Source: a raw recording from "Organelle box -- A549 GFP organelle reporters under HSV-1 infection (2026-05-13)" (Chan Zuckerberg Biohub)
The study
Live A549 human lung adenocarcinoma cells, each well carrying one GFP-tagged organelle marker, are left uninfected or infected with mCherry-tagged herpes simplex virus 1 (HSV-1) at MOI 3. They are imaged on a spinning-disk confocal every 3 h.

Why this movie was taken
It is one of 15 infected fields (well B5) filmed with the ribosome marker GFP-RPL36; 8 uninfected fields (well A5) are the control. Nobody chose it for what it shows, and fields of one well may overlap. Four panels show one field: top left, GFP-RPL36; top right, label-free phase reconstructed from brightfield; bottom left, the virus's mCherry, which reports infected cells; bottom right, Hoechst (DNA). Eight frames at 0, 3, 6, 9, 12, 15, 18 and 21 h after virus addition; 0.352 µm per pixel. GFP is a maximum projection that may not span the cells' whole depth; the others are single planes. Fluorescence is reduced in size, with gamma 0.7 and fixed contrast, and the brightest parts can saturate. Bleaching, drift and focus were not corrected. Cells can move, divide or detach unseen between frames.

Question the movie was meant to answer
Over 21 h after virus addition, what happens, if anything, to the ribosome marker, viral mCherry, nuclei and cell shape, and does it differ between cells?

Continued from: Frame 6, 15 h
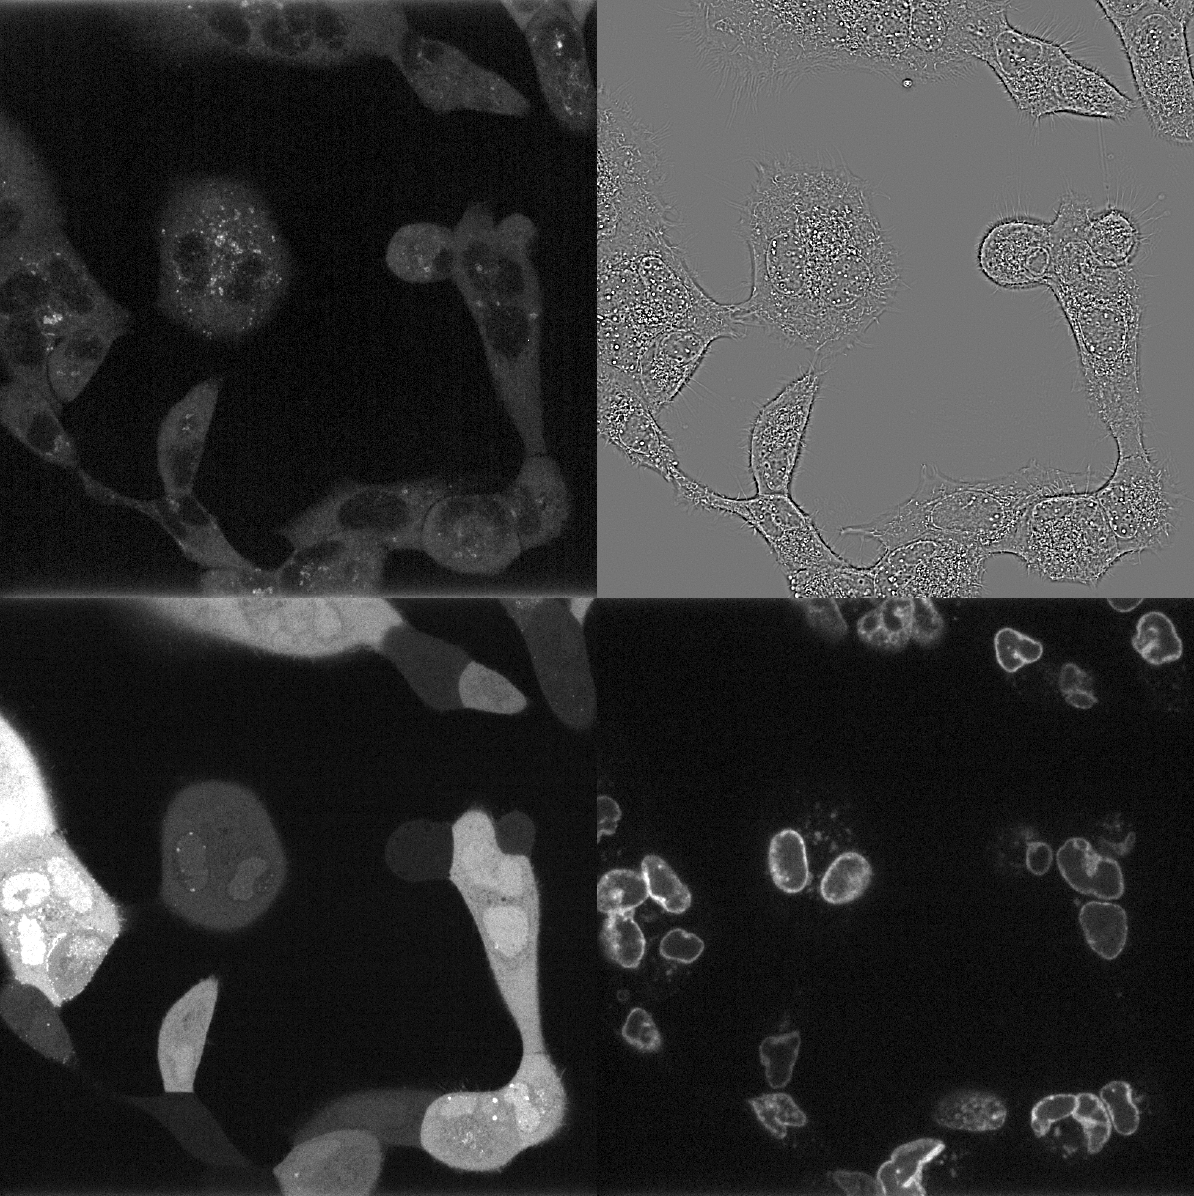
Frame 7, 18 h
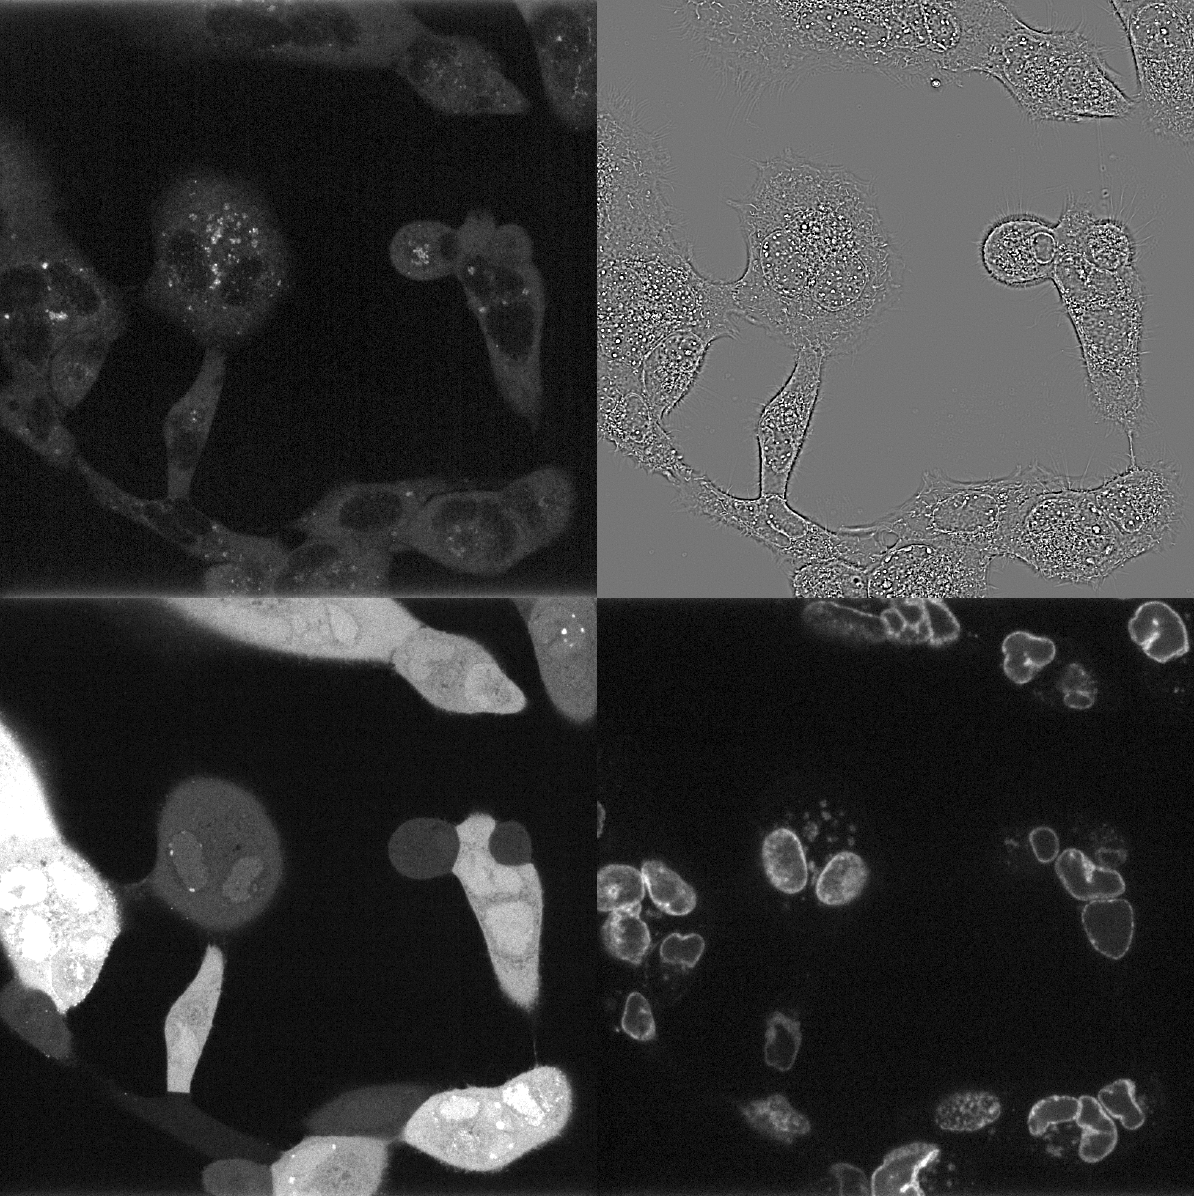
More infected cells now appear to be fusing, while others keep strictly separate cytoplasm. At the upper right, the dim cell has risen several-fold to nearly the level of the adjoining sheet, and the sharp mCherry step between them has almost gone; the tip cell on its other side still keeps a shallow, curved border. Likewise, the horseshoe cell and its neighbour have lost the GFP-RPL36 border and share one smooth outline, so I now favour fusion there over separate expression. The formerly dim left-patch cell has also reached the patch's level, though its outline remains. Some HSV-1 strains and mutants form syncytia, for instance when UL24 is altered (PMC10535440).

Fusion is not general: two dim rounded cells still abut the right-hand pair with sharp, roughly six-fold steps. That pair has retracted from the cell below, leaving a thin thread.

Late infection also advances at the upper-right edge, where mCherry has risen and bright nuclear dots have appeared. The very large cell's mCherry stalls; its GFP-RPL36 specks are coarser between the nuclei and largely coincide with small Hoechst-positive bodies, and similar specks brighten in one dim rounded cell. Uninfected flat cells carry finer specks in both signals, so these may be enlarged lysosomes rather than a viral structure.

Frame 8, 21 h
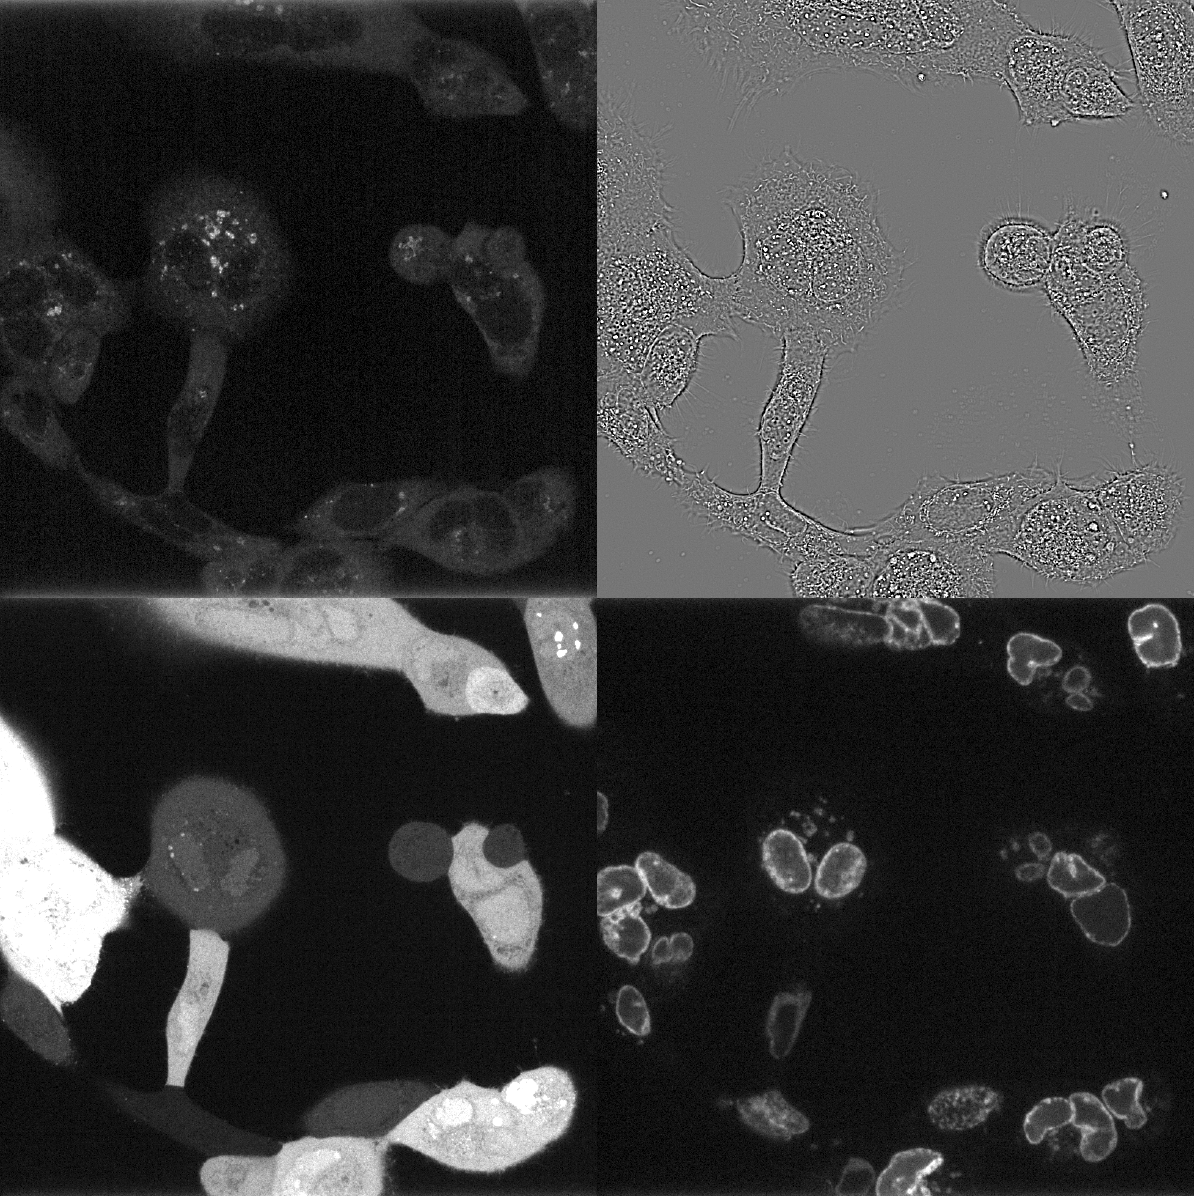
Viral mCherry may now be spreading partly by cell fusion, because one dim cell at the lower edge has jumped more than three-fold to nearly its bright neighbour's level and the step between them has almost gone. A separate surge in its own expression is possible, since an outline remains. At the upper right, the tip instead stands out more sharply as a brighter, rounded compartment, so it is probably a separate cell still raising its own expression, while its neighbour stays merged with the sheet.

Other borders hold: the narrow cell broadens against the very large cell without sharing mCherry, and the right-hand pair retracts while its dim partners stay dim.

A few nuclei lie as small Hoechst-ringed pieces. Those at the tip were already paired at 15 h, and the one beside the pair was dumbbell-shaped at 12 h; only the two-lobed nucleus in the left patch has newly split in this plane. This favours lobing cut by one optical plane over a late wave of fragmentation. At the upper-right edge, viral nuclear dots enlarge. GFP-RPL36 nucleoli do not recover and specks stay coarse, yet no infected cell visibly lyses by 21 h.

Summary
HSV-1 replicates its DNA in the host nucleus but borrows host ribosomes, whose large subunits carry GFP-RPL36 and are assembled in nucleoli. At 0–3 h the cells look ordinary: bright nucleoli, textured chromatin, at least one probable division and no detectable viral mCherry. At 6 h most cells have begun to contract and lose cytoplasmic GFP-RPL36, while mCherry appears only in the left patch and right-hand pair. It becomes strong there by 9–12 h. Late starters, such as the upper sheet and horseshoe cell, rise steeply by 15 h, whereas several cells stay dim. Over 9–15 h, chromatin moves to nuclear rims and mCherry becomes higher in several emptied nuclei, consistent with expanding replication compartments; in other work chromatin is displaced as these enlarge between 6 and 11.5 h (PMC6832731). Nucleolar GFP-RPL36 fades or disappears in many cells, sometimes late, and coarse cytoplasmic specks grow in a few. By 21 h cytoplasmic GFP-RPL36 is down by about 60%. Several neighbouring cells probably fuse, the right-hand pair between 3 and 9 h, but none visibly lyses by 21 h.

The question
The movie answers this largely. Viral mCherry rises at different times and to different levels (6, 12, 15 and 21 h), so neighbours at 21 h range from saturated to faint. Chromatin moves to the rim and nucleoli lose GFP-RPL36 (compare 0, 12 and 15 h). These changes often accompany mCherry but do not scale with it: the very large cell changes at modest mCherry, while two faint cells near the bottom keep speckled nuclei at 21 h. The uninfected fields show what to assign to infection. There cells spread from about 60–65% of the field to almost all of it, divide, keep bright nucleoli and hold or raise their GFP-RPL36; here coverage falls from about 70% to 50% by 9–12 h. Bleaching and ordinary motility therefore do not explain the dimming and contraction, although lost synthesis and degradation of the ribosome marker cannot be separated. The three control fields come from one other well, and single-plane Hoechst limits judgements of nuclear shape.

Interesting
1. Infection stalls in some cells. The very large cell has rimmed nuclei and no bright nucleoli by 15 h, yet its mCherry levels off; a lower cell plateaus from 9 to 18 h and a left-edge cell from 12 h. Small cells stall too, so dilution in a large volume is a poor general explanation. Both probable daughters of the lower-left division seem to stay dim, at about a tenth of the nearby patch or less. In other work most infected cells that pass through mitosis stop expressing HSV-1 genes (PMC5750403). I am confident of the plateaus, less so of the lineage across 3 h gaps. Imaging every few minutes with a cell-cycle reporter, plus ICP8 and late-protein staining, would test it.

2. In the very large cell, coarsening GFP-RPL36 specks largely coincide with small Hoechst-positive bodies outside the nuclei. Uninfected flat cells carry finer specks in both signals, so infection may enlarge an existing compartment, probably lysosomes; autofluorescence, micronuclei or aggregates are alternatives. Confidence in their identity is low because the GFP is projected. LysoTracker, LC3 and lamin staining, unlabelled cells and autophagy inhibitors would separate these.

3. Fusion is selective. The right-hand pair, two separate cells at 3 h, shares one outline and even mCherry by 9 h; the left patch and upper sheet fill evenly around several nuclei, and the horseshoe cell loses its border at 18 h. Another infected field of this well also forms large multinucleate cells. Yet the dim rounded cells keep sharp steps against the pair from 15 to 21 h. I am fairly confident of fusion in the pair and horseshoe, less so elsewhere. Membrane labelling, photobleaching across borders and fusion-defective gB virus would test it.

